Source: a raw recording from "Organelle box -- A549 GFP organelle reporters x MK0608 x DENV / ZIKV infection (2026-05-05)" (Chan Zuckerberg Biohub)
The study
Live A549 human lung adenocarcinoma cells, each well carrying one GFP organelle marker and one mCherry virus reporter, are filmed with or without dengue or Zika virus, and with MK-0608 (an inhibitor of viral genome replication) or its solvent DMSO.

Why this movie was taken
It is one of 16 fields of the uninfected, 30 µM MK-0608 arm, which shows the drug without virus; companion wells are uninfected with DMSO and Zika-infected with DMSO. Top left: GFP-TOMM20 (mitochondrial outer membrane), maximum projection that may not span the whole cell depth. Top right: label-free phase, one plane. Bottom left: mCherry pAL17, a Zika translocation sensor; from general knowledge, such sensors are anchored in the endoplasmic reticulum and enter the nucleus when cut by viral protease. Bottom right: merge, GFP green, mCherry magenta. Spinning-disk confocal, 0.353 µm per pixel; four frames at 0, 6, 12 and 18 h after the first. Display gamma 0.7, fixed contrast, bright parts may saturate; no bleaching, drift or focus correction. Cells can move, divide or detach unseen between frames.

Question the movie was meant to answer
In uninfected cells given MK-0608, what do the mitochondria, the sensor's distribution and the cells themselves look like over 18 h, and does anything change?

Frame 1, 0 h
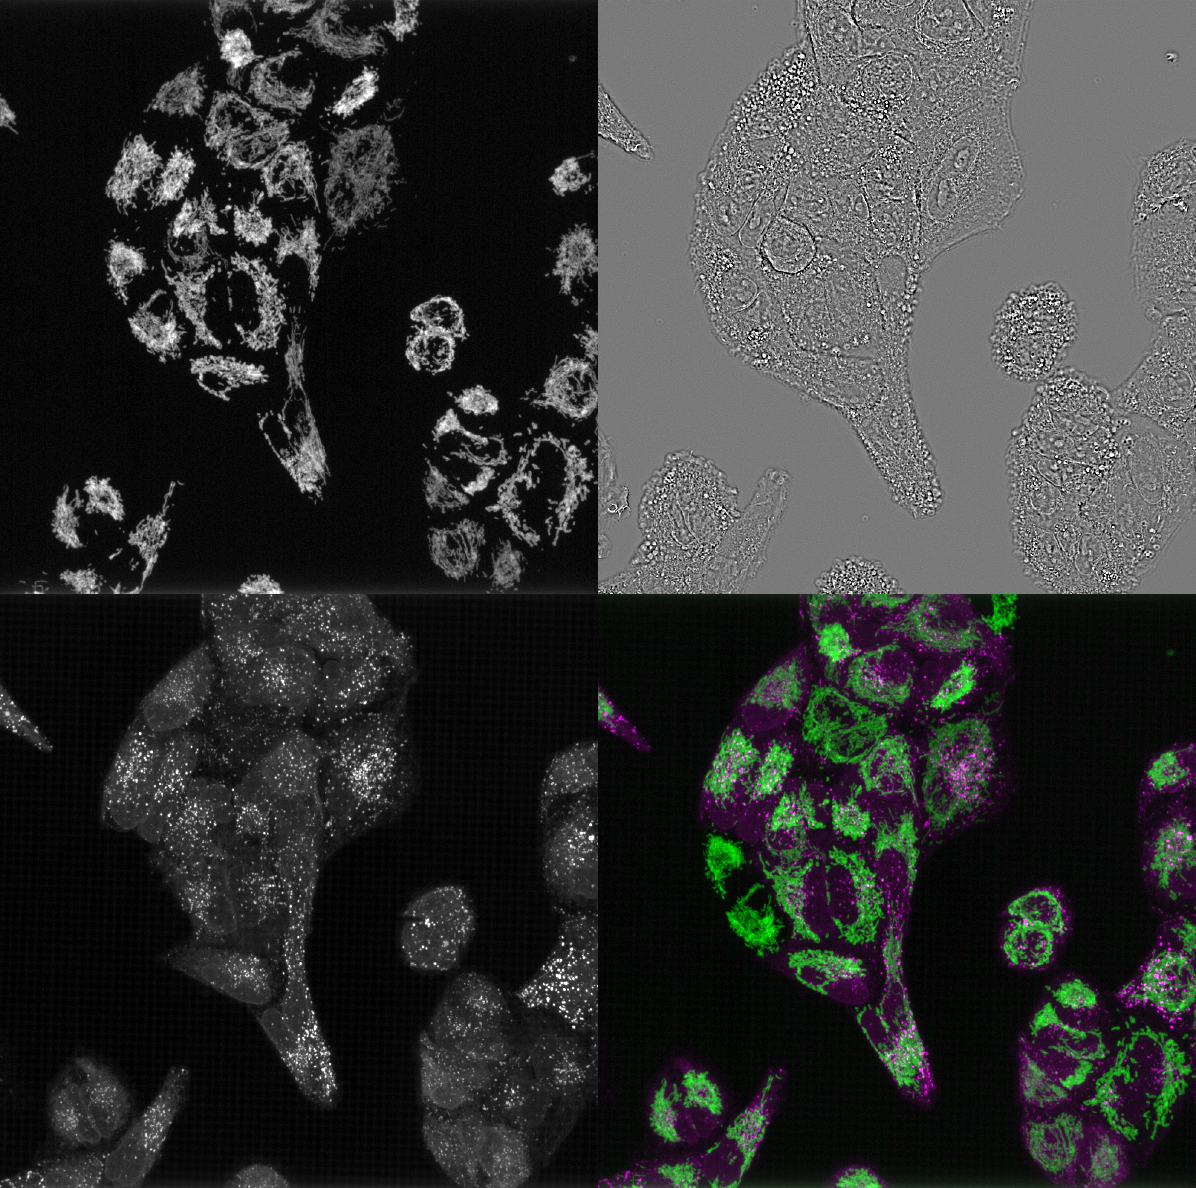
These A549 cells are lung epithelial tumour cells that grow as cohesive islands, and here they test what MK-0608 does when there is no virus to inhibit. The drug is a nucleoside analogue that, once phosphorylated in the cell, stops the flavivirus polymerase from extending RNA. Some related 2'-C-methyl ribonucleotides are also used by the mitochondrial RNA polymerase [PMC3499576], so mitochondria are a sensible place to look for off-target stress. Without Zika protease the sensor should stay uncut and tethered outside the nucleus.

At this first time point the cells look healthy: they are spread and closely joined, with an elongated cell extending from the main island. GFP-TOMM20 outlines mostly threadlike mitochondria crowded around nuclei, with shorter pieces in some cells and long filaments aligned along the extended cell. Nothing suggests wholesale fragmentation. One isolated, rounded cell body holds two mitochondrial rings, so it is probably binucleate or a recently divided pair. Inside the main island, a cell weak in TOMM20 has a sharp, round outline, as if it sits on, or inside, its neighbours.

The sensor forms a dim haze with many bright puncta and shows no clear, general nuclear accumulation. The puncta may be mCherry that has collected in lysosomes, where it resists degradation, or aggregated reporter. In the large cell on the island's flank they already gather around the nuclei. Expression varies: two cells at the island's edge carry TOMM20 with no detectable sensor haze, so they could not report cleavage, and one cell inside the island is dim but not empty.

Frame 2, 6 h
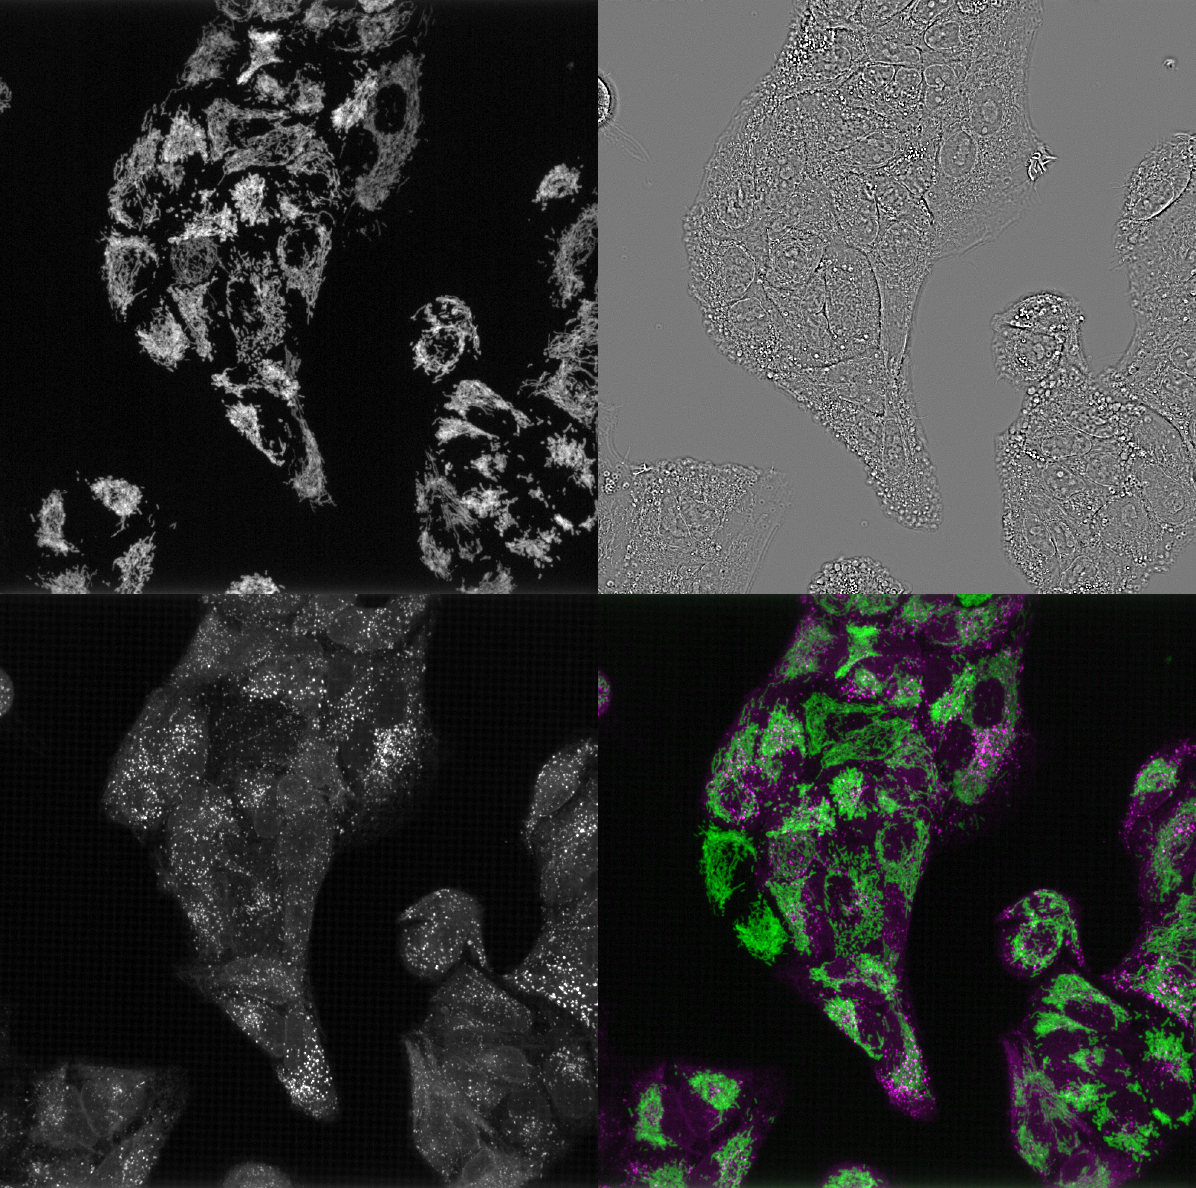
The cells are still crawling, spreading and adhering, so this dose of MK-0608 has not shut down motility by 6 h. The isolated rounded body has flattened, its footprint growing by roughly a third, and now joins the neighbouring island through a narrow bridge. It still holds two mitochondrial groups within one outline, which fits a binucleate cell but does not exclude a pair. The small group beside the main island has spread into a broader sheet, while cells in the main island have shifted and filled in the base of its tail. Such movement needs actin remodelling and ATP.

One cell has done the opposite: at the field's border, a cell that was spread at 0 h is now a bright-rimmed ball, with thin retraction fibres still marking its old footprint. Cells entering mitosis round up this way, and the fibres keep a memory of the spread shape [PMC7614879], so it is probably dividing; a cell losing its adhesion can look the same.

TOMM20 still marks long filaments in many cells. A central cell holds mostly short, scattered pieces, but it is flat, not rounded, and short pieces were present there earlier, so this looks like cell-to-cell variation rather than mitosis or a uniform drug effect. Functional loss could precede any change in shape.

The sensor remains hazy and punctate without general nuclear accumulation, as expected without viral protease. In the large flank cell, puncta still cluster beside the two nuclei, now visible as separate sensor-poor ovals.

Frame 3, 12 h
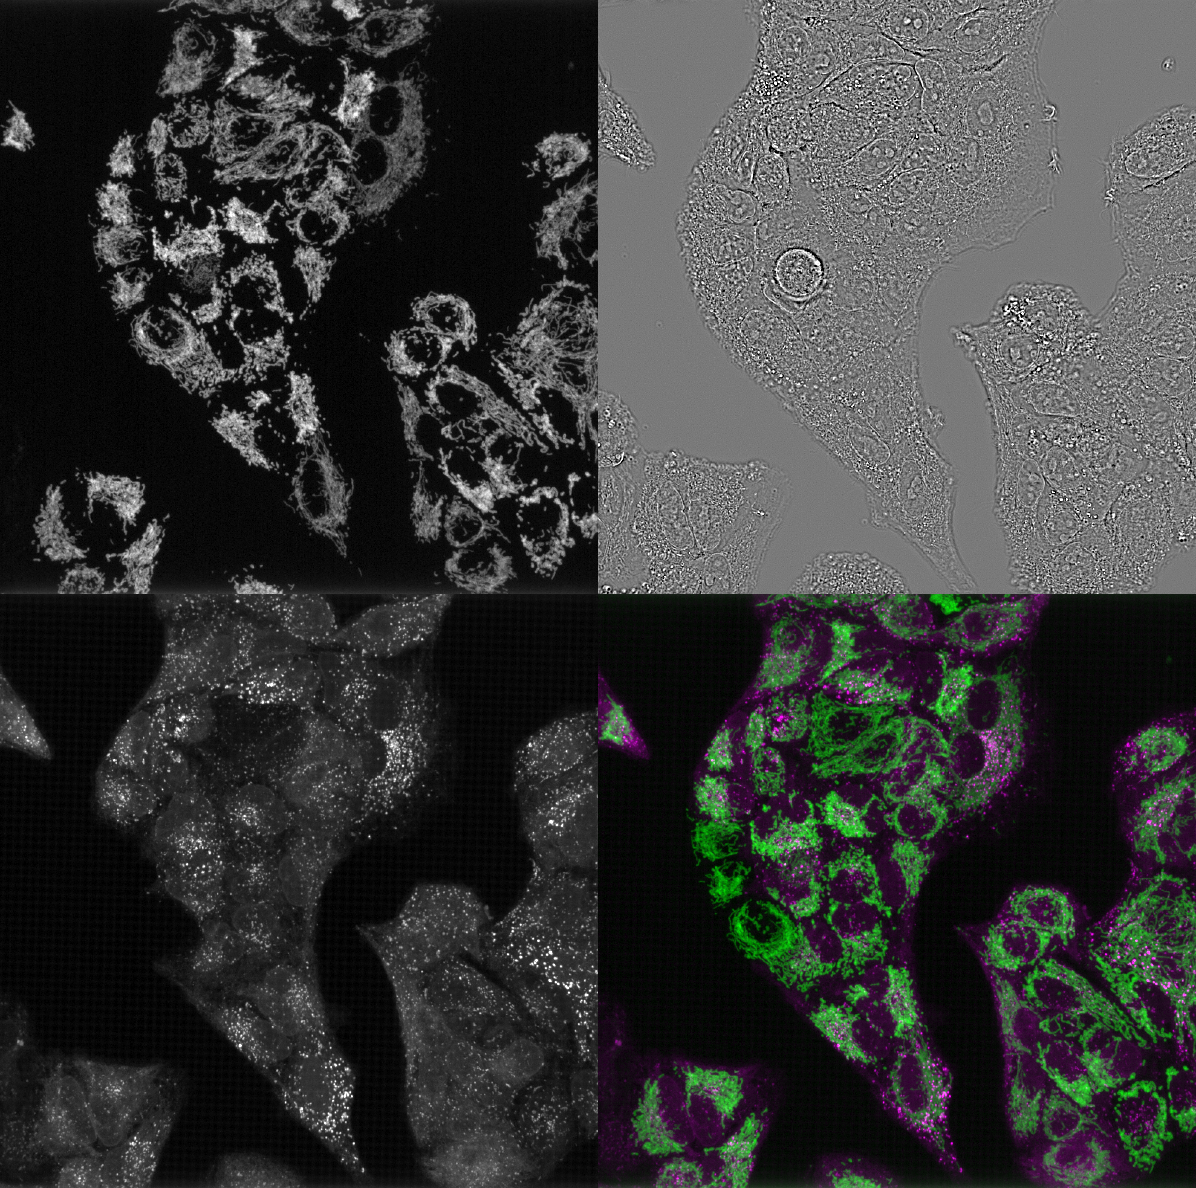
The cells still seem able to divide on MK-0608. One sensor-poor cell at the main island's edge has been replaced by two smaller, touching sensor-poor cells, probably its daughters, though the division itself fell between frames. The cell that had rounded at the field's border has spread again along its old track, as cells do after mitosis, though its sister, if there is one, is out of view.

Inside the island, the cell weak in TOMM20 is now a bright-rimmed sphere about 18 µm across. That fits mitotic rounding, but it could equally be dying. The same place already held a sharply outlined round cell at 0 h, and a crescent-shaped edge now underlies the sphere, so it may instead be perched on, or enclosed by, a neighbour.

The central cell's scattered mitochondria now border two nucleus-sized spaces, so it may have divided too. Its mitochondria were short while it was flat at 6 h and are still short, so mitotic fission alone explains them poorly; a stable trait of this cell fits better. TOMM20 filaments remain long elsewhere, including in the tail cell, which has advanced into a pointed process.

The former isolated body now joins its neighbours broadly, so adhesion is intact. In the large flank cell, the sensor haze stays out of the two nuclei. Slightly brighter haze over some other nuclei could reflect cell thickness and is not evidence of cleavage.

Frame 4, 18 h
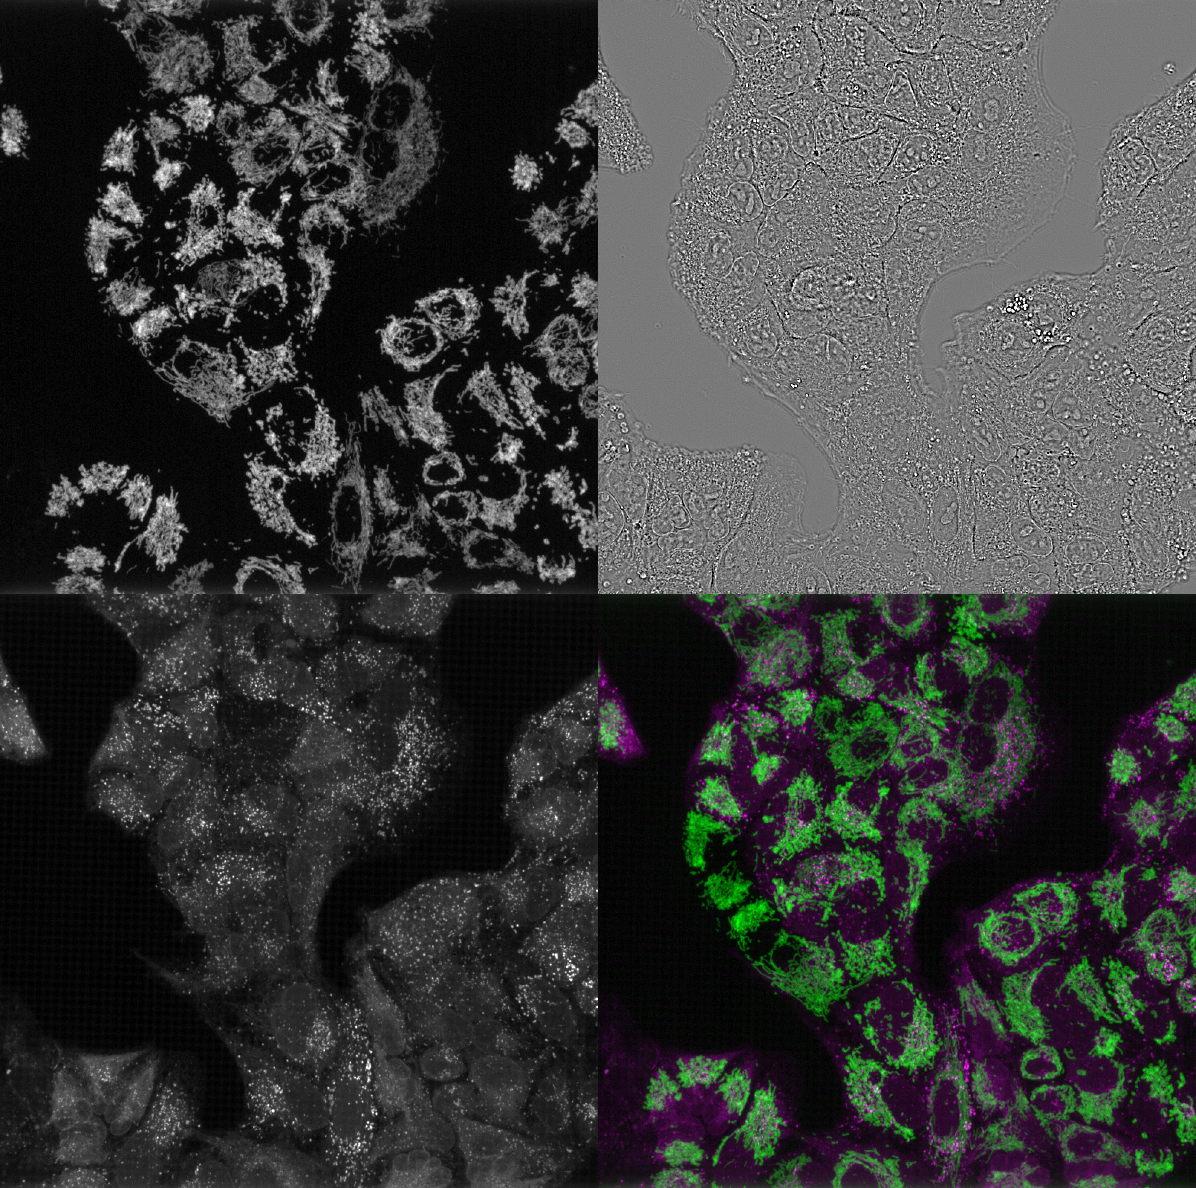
The islands have joined into a nearly continuous sheet: cells now cover almost four-fifths of the field, up from about two-thirds at 12 h. The main island's tail has broadened and met its neighbours, so migration and adhesion still work after 18 h on MK-0608. The spindle-shaped cell at the junction is probably the former tail cell, with long TOMM20 filaments along its axis.

Division probably continues. In the small group beside the main island, two cells with a straight border between them have given way to about four smaller ones, their mitochondria set around a cluster of nuclei. The sensor-poor patches along the main island's edge now number four rather than three, perhaps from another division.

The sphere has lost its bright, complete rim. A partly outlined oval body with a weak, threadlike TOMM20 network lies in its place, which argues against death, but no clear daughter pair confirms mitosis. A perched or enclosed cell remains possible.

Mitochondria look more compact in several cells, and some long parallel arrays have given way to tangles or shorter pieces. Uninfected DMSO fields also become more compact as they fill, so crowding is the simpler cause. Short isolated pieces stay at about 6% of TOMM20 length, much as at 12 h, which argues against wholesale fragmentation, though respiration was not measured. The sensor remains hazy and punctate, without general nuclear accumulation, as expected without viral protease.

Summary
A549 cells grow as joined islands, and their mitochondria and cytoskeleton support their spreading and migration. MK-0608 targets a viral polymerase that is absent here, so any effect would be off-target, possibly on mitochondrial transcription. At 0 h the cells were spread and cohesive, apart from one isolated rounded body. TOMM20 formed mostly perinuclear threads, with long filaments in an elongated tail cell. By 6 h the rounded body had flattened and bridged to its neighbours, and a cell at the field's border had rounded onto retraction fibres, probably for mitosis. By 12 h that cell had spread again, two smaller sensor-poor cells had replaced one, probably through an unseen division, and a weakly TOMM20-labelled cell formed a bright-rimmed sphere. By 18 h the islands had joined, two cells of a small group had become about four, and an oval cell occupied the sphere's place. Mitochondria looked more compact in several cells but stayed filamentous in others. The sensor remained hazy and punctate, as expected for uncut reporter, though its puncta moved within cells.

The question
Little changes that can be pinned on the drug. All four frames show attached, motile cells and no widespread death, and each interval holds a probable sign of division. Cell cover rises from 56% to 79% of the field; two uninfected DMSO fields also filled in (60 to 72% and 50 to 75%). Mitochondria vary between cells and become more compact in several by 18 h, but so do those in the DMSO fields, so crowding is the likelier cause. Short isolated pieces stay at 5–6% of TOMM20 length here and 5–7% in DMSO, while in one Zika field they rose from 6.5% to 9%. TOMM20 brightness fell by about 12% here and 12–19% in DMSO, so the fall is not a drug effect. The sensor shows no general nuclear accumulation in any frame, whereas in the Zika field many nuclei fill brightly by 12 h. With one well per condition, a small effect could be missed. Shape also says nothing about respiration or mitochondrial RNA, and six-hour gaps could hide brief stress, divisions or lost cells.

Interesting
1. A weakly TOMM20-labelled cell persists inside the island, sharply outlined and round at 0 h, a bright-rimmed sphere over a crescent-shaped edge at 12 h, and a partly outlined oval at 18 h. Repeated roundness fits one mitosis poorly. It could be a perched cell or one enclosed by another (entosis), which leaves the host nucleus crescent-shaped [PMC10907354]. Confidence is low, since identity across frames is uncertain and the crescent may not be a nucleus. Ten-minute imaging with DNA and membrane dyes would distinguish them.

2. Sensor puncta concentrate toward the tip of the tail cell from 0 to 12 h. In the large binucleate flank cell they gather around the nuclei from the start and loosen gradually. If they are lysosomes, where mCherry stays fluorescent [PMC3931630], their position may follow migration or spreading. The pattern is clear, but their identity is a guess; LysoTracker or LAMP1 would test it.

3. Sensor-poor, TOMM20-positive cells stay together along the island's edge, two at 0 h, three at 12 h and four by 18 h. This suggests a clone that lost or silenced the reporter, with moderate confidence. A similar cluster in a DMSO field shows the drug is not needed. Lineage tracking and reporter-DNA measurements would test it. Such cells would be missed as infected in virus wells.

